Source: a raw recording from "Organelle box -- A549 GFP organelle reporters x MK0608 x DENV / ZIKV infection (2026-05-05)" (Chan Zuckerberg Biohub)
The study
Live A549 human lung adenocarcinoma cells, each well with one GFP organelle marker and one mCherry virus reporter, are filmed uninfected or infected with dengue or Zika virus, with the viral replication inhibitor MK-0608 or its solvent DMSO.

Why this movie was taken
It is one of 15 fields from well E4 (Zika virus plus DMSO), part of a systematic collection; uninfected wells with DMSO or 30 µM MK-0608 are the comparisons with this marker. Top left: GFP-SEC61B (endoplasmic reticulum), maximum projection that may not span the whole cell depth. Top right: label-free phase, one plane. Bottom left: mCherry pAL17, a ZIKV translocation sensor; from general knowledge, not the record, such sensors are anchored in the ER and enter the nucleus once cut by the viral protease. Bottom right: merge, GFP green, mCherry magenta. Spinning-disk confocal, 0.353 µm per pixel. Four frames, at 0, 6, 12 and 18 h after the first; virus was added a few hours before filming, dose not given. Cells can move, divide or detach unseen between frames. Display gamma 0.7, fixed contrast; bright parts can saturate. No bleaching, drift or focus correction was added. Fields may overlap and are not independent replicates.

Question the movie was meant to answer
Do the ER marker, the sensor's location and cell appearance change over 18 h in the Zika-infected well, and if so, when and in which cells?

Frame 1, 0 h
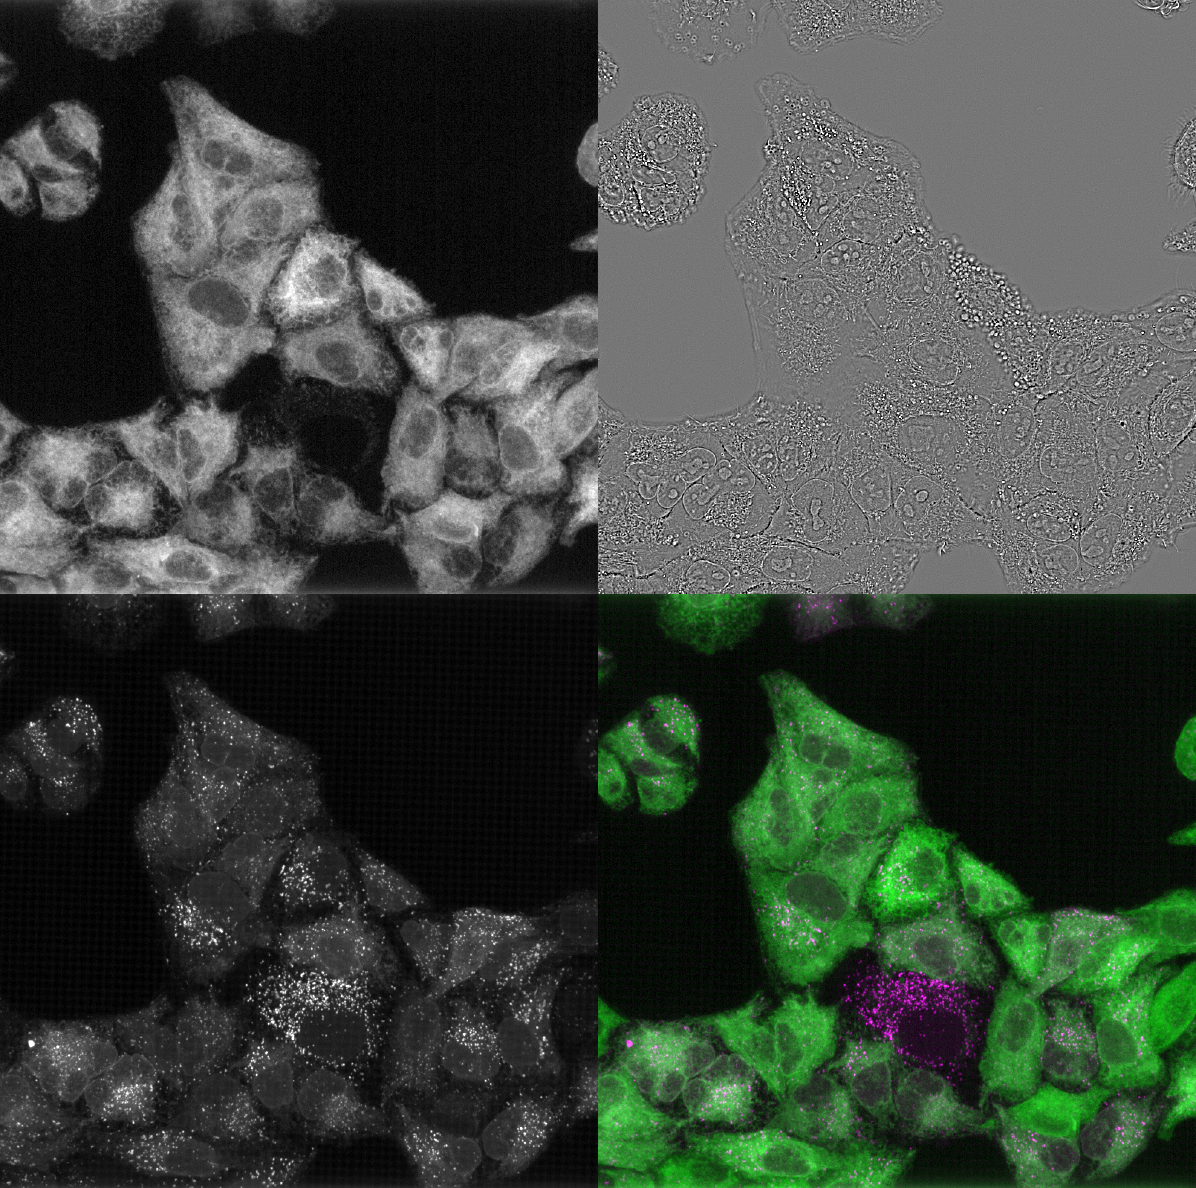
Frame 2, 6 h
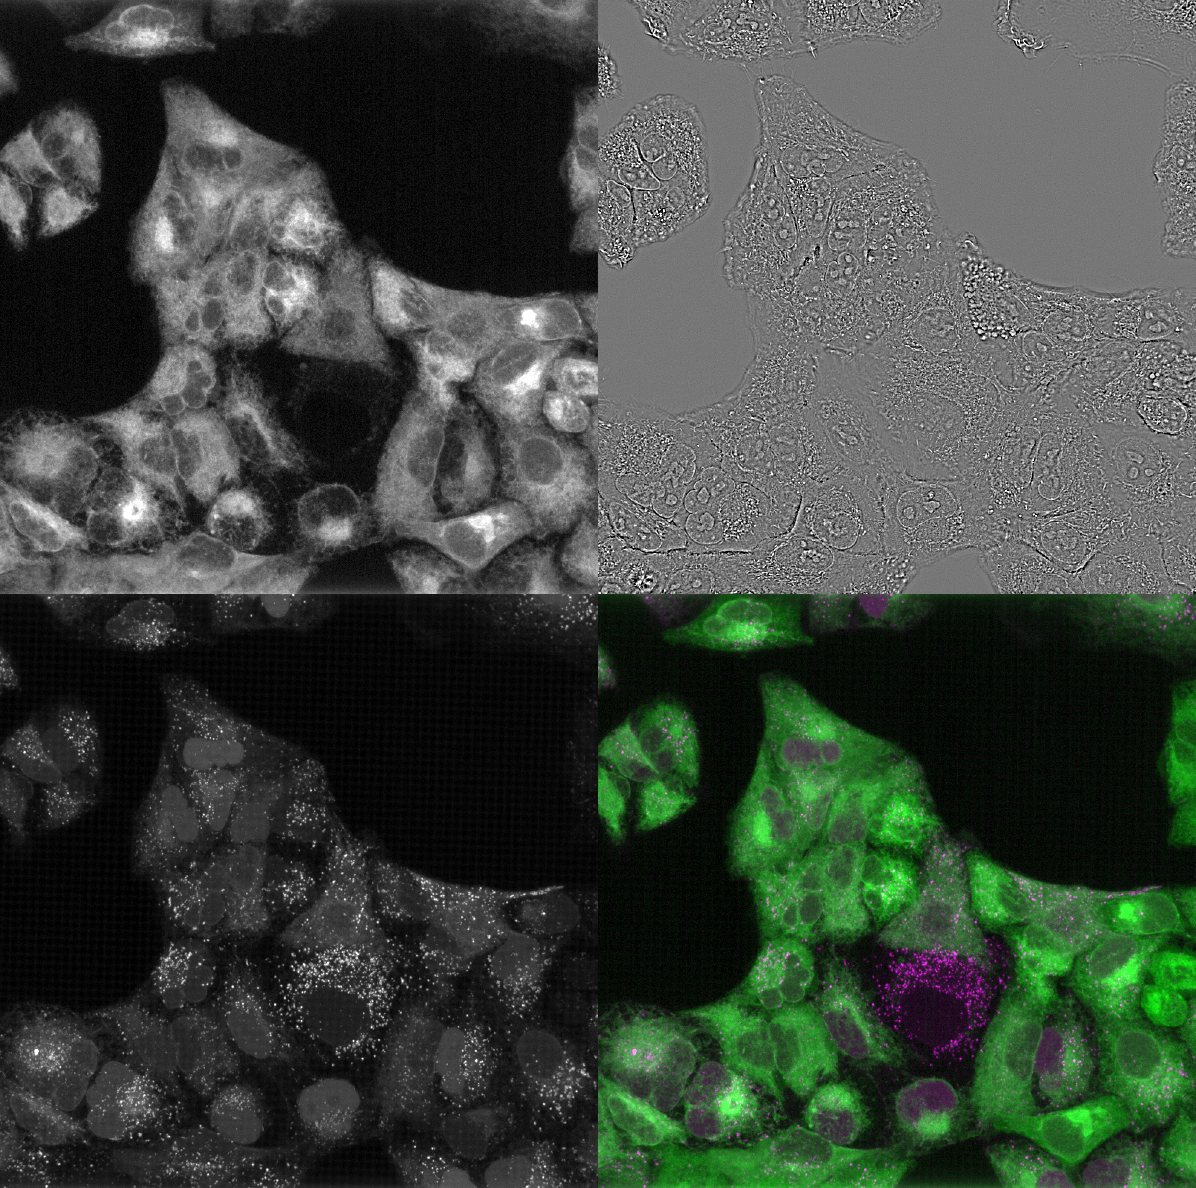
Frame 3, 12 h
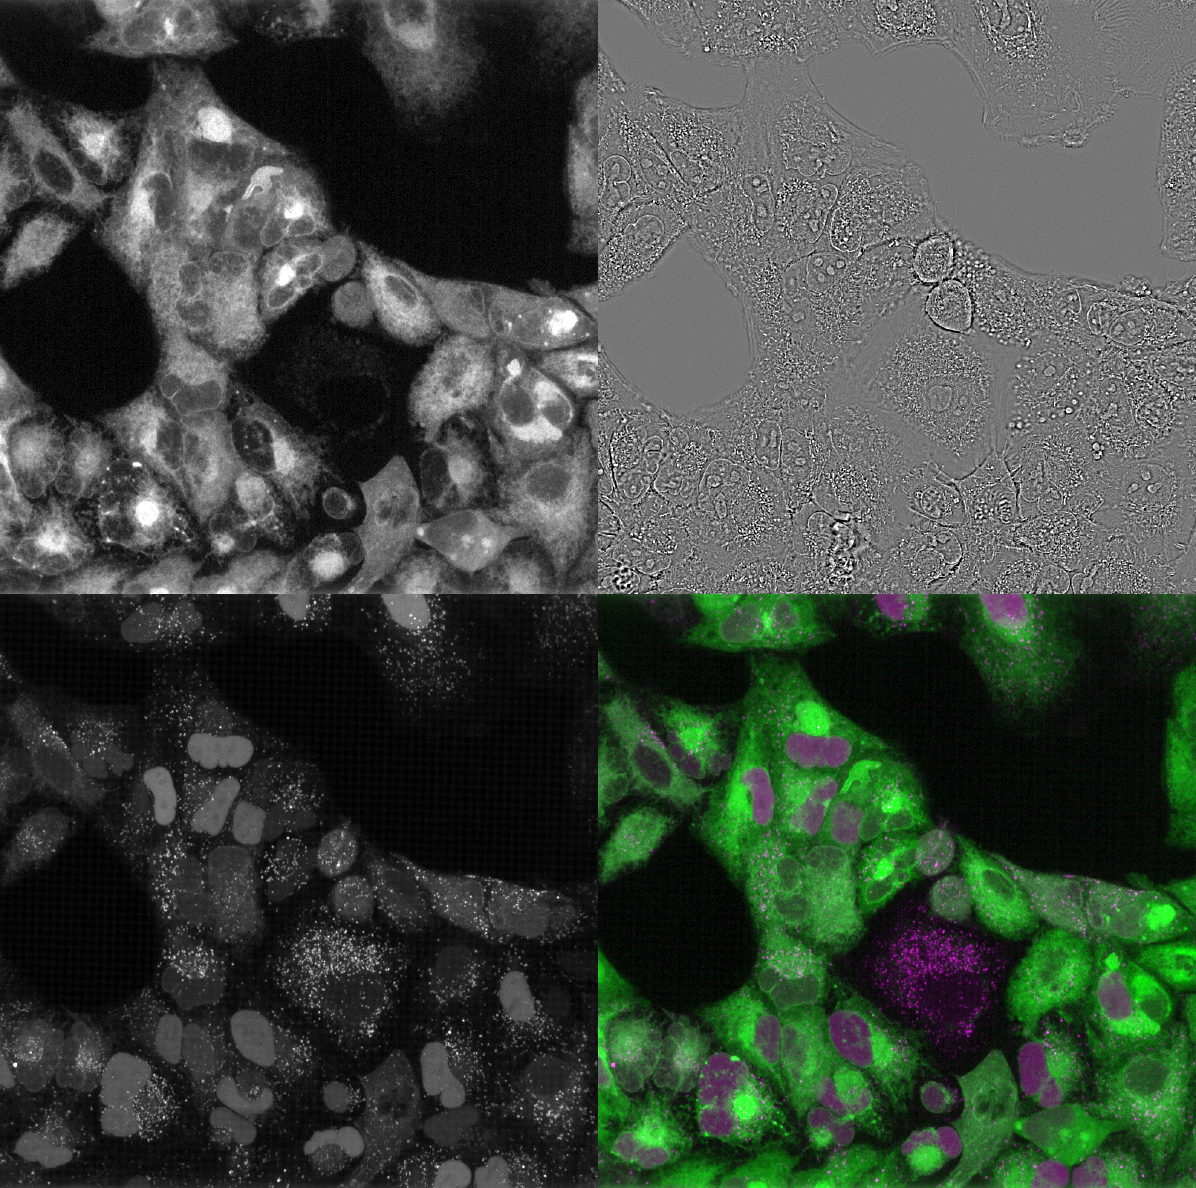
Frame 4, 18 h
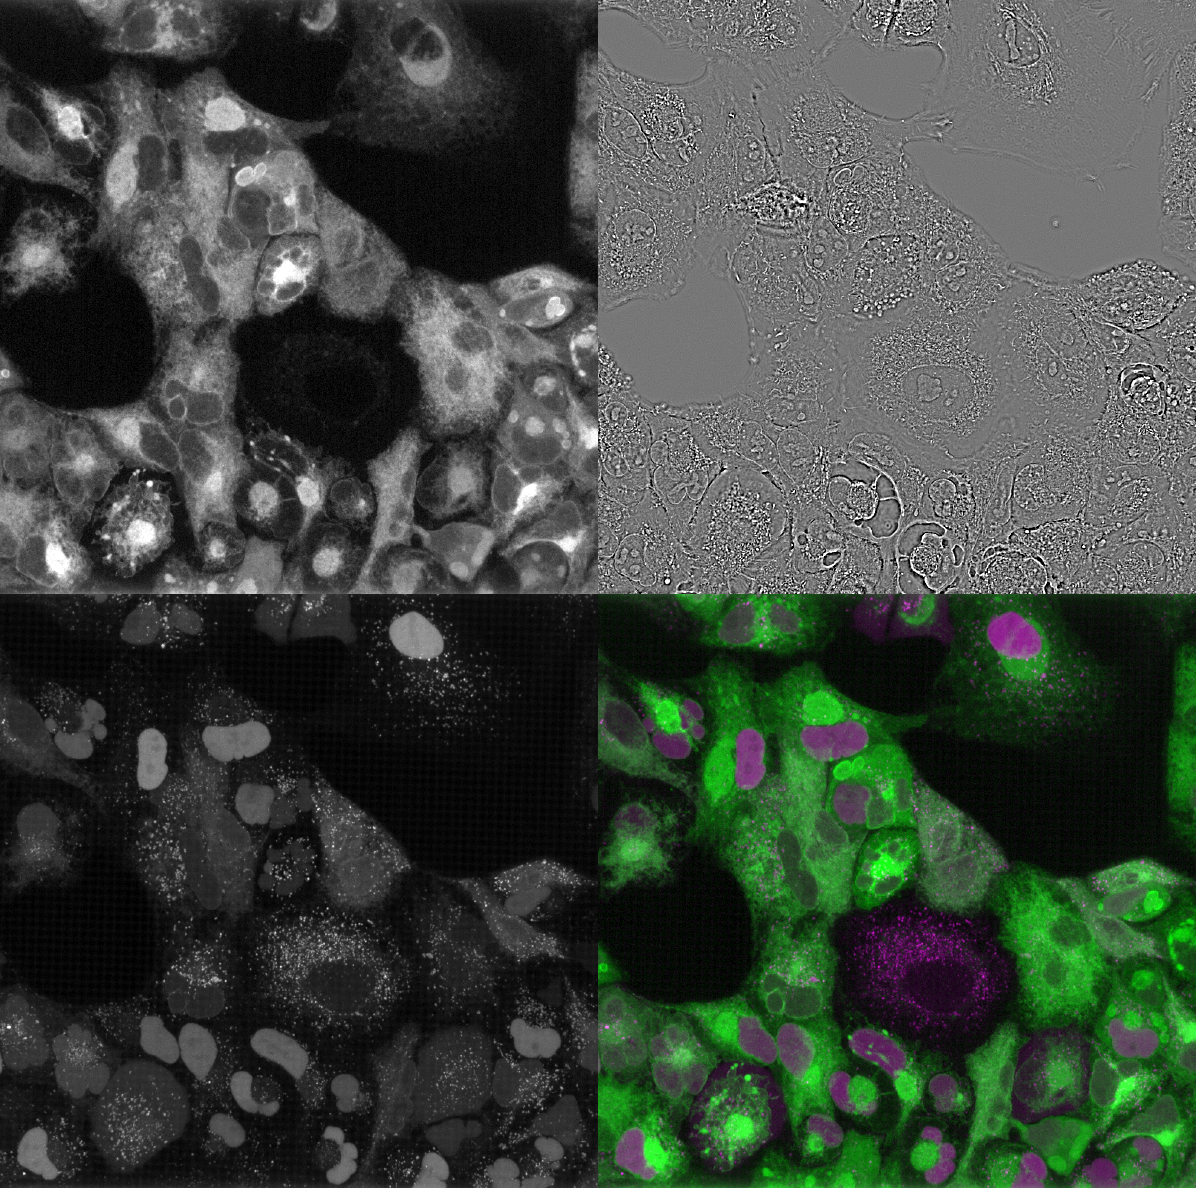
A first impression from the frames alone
SEC61B forms a smooth folded ribbon at 12 h and paired bright-rimmed ovals at 18 h, unlike the fuzzy masses elsewhere. The frames show a bright, sharp-edged curved ribbon at 12 h and, close by at 18 h, two small ovals with bright rims and paler centres. Most lower-island cells instead have a solid mass with a fuzzy, network-like edge. Flavivirus infection is known to produce convoluted membranes and vesicle packets, and overexpressed ER membrane proteins with weakly self-associating GFP can stack ER into organised smooth ER. The ribbon and ovals look more like stacked sheets or whorls than clustered replication vesicles, so the virus may produce a second ER architecture, or infection may unmask a reporter artefact. That the ribbon became the ovals is inference.

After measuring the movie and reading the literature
Zika-infected cell shows ribbon, then rimmed ovals
In one cell of a Zika-infected well, a marker of the cell's internal membrane network formed a smooth bright ribbon and, six hours later at the same spot, two bright-rimmed ovals; clearly rimmed bodies turned up at three sites in two of three infected fields and in none of three uninfected fields at 12-18 h, but what they are was not tested.

What cannot be decided comes first. These four frames hold no electron microscopy, second ER marker, viral stain, death dye or infected drug-treated well with this marker, so what the bodies are, and whether the virus causes them, is untested.

What is seen is one event in one cell. At 12 h a sharp-edged SEC61B ribbon about 16 µm long lies in the upper island; at 18 h two touching ovals sit at nearly the same spot. Their projected areas, 91.8 and 90.1 µm2, and brightness nearly match, so one structure rearranging is likely, but a 6 h gap separates them. The neighbouring nucleus gains sensor from 0.08 to about 0.2 while the ovals match the cytoplasm, so they are not nuclei. Their edges are among the sharpest 3% of 192 high-contrast detections.

Several measurements limit this. Contrast and interior texture are ordinary, and the solid tip mass is nearly as sharp. The rim is clear in line profiles but only about 5% when averaged round both ovals, and a maximum projection could produce or exaggerate it. Clear rims were found by eye at three sites in two of three infected fields, and at none in three uninfected fields at 12-18 h. One further candidate is saturated and has no rim; another has only a weak one. One of the three rings has more sensor than its surround. An earlier mass was visible at 3 of 5 sites checked, and not at the target's spot, so I do not claim that fuzzy masses turn into ovals.

The wider change is stronger: high-contrast ER bodies of all shapes number 192 in six infected field-frames at 12-18 h, and 4 in six uninfected ones. All infected fields come from one well. This agrees with known gathering of ER in Zika-infected cells, and does not by itself establish a second architecture.

Compacted ER is the best reading, about 60%. Debris or an engulfed or dying body is the main rival, about 30%: several bodies have phase outlines and diffuse-GFP host cells, and an uninfected rounded cell at 6 h has a bright condensed core. Stress whorls, reporter stacking and compacted viral membranes are not separable. The nearest paper opened describes oval ER whorls up to 5 µm marked by GFP-Sec61beta under drug stress. What is left as new is one live sequence in a Zika-infected cell. No paper comes with the record.

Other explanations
1) Stress-type ER whorl: oval GFP-Sec61beta rings; E4_3 ring is 5.3 x 4.8 µm. Against: big oval exceeds 5 µm, centres not dark, no stress marker. ~25%, a subtype of the lead.
2) GFP-driven stacking (OSER artefact): same look. Against: none in 3 uninfected fields with this marker at 12-18 h, but infection could unmask it. Tag type not in the record. ~15-20%, also inside the lead.
3) Compacted viral convoluted membranes/replication compartment: fits the well-wide masses; no viral stain; sharp rims unlike the fuzzy masses. ~15-20%, also inside the lead.
4) Dying-cell debris, engulfed body or bleb: ~30%. For: ovals and two E4_3 bodies have phase edges (97.5, 99.6, 95.9 percentile); several host cells have diffuse GFP and look degenerate; an uninfected rounded cell, E2_15 f2, has a bright GFP core. The E4_3 (342,270) ring has more sensor than its surround (0.127 against 0.061), through overlap with a nucleus or a different nature. Against: ribbon shape; cluster 556 and the tip mass lack a phase edge (61.5, 70th percentile).
5) Nuclear envelope or micronucleus: ~3% for the target (GFP-bright, sensor-poor interior; nuclei the reverse); not excluded for (342,270).
6) PROJECTION AND DISPLAY: the maximum projection could create the rim, close a sheet into an oval or merge bodies at different depths; bright area and sharp edge are harder to fake. Saturation, focus and bleaching do not explain it. Whole-body display artefact ~2%; rim exaggerated or produced by projection ~25%.

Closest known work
Nearest: PMC8026990 (opened in passages). ER stress makes multilayer ER whorls, elongated oval rings up to 5 µm, labelled by GFP-Sec61beta and endogenous Sec61beta; overexpression does not enhance them; it cites whorls in herpes-infected cells and GFP-driven OSER. Differs: drug stress, NRK cells, EM proof, no flavivirus.
PMC7708840 (opened in passages): Sec61beta-GFP in Zika-infected U87 cells, fixed at 48 h: crescent of dense tubular ER. Same virus and marker; no rimmed ovals or ribbon in passages read.
PMC10754076 (opened in passages): live Zika-infected HeLa, ER clusters converge into a perinuclear mass; matches the fuzzy masses.
PMC8430881 (opened in passages): OSER crystalloid, whorled or lamellar, also with monomeric GFP; plants.
PMC9640912, PMC8435300, PMC3480448, PMC11721386: opened by word search; no whorls or rimmed ovals among hits.
Snapp 2003: not available, known only through citations.
LEFT AS NEW: one live sequence of ribbon then ovals in a Zika-infected cell, of unknown nature. Absence from print rests on ten searches and passages, not full reads.

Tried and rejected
Nuclear envelope: rejected for the target, not for E4_3 (342,270). Saturation: rejected for the target, but it removes (543,253) from the rimmed set. Low-contrast detector counted ordinary cytoplasm in uninfected cells; the stricter cut still gives false hits. Rim/core ranking did not separate rings from noise: top hits included ordinary cells and an MK-0608 cell. First phase test gave NaN, redone with a control nucleus. Watershed split of the ovals failed; its sizes are not used. Interior texture did not separate ribbon from masses. A general fuzzy-mass-to-oval conversion, claimed in my first draft, is withdrawn: 3 of 5 sites, and not the target.

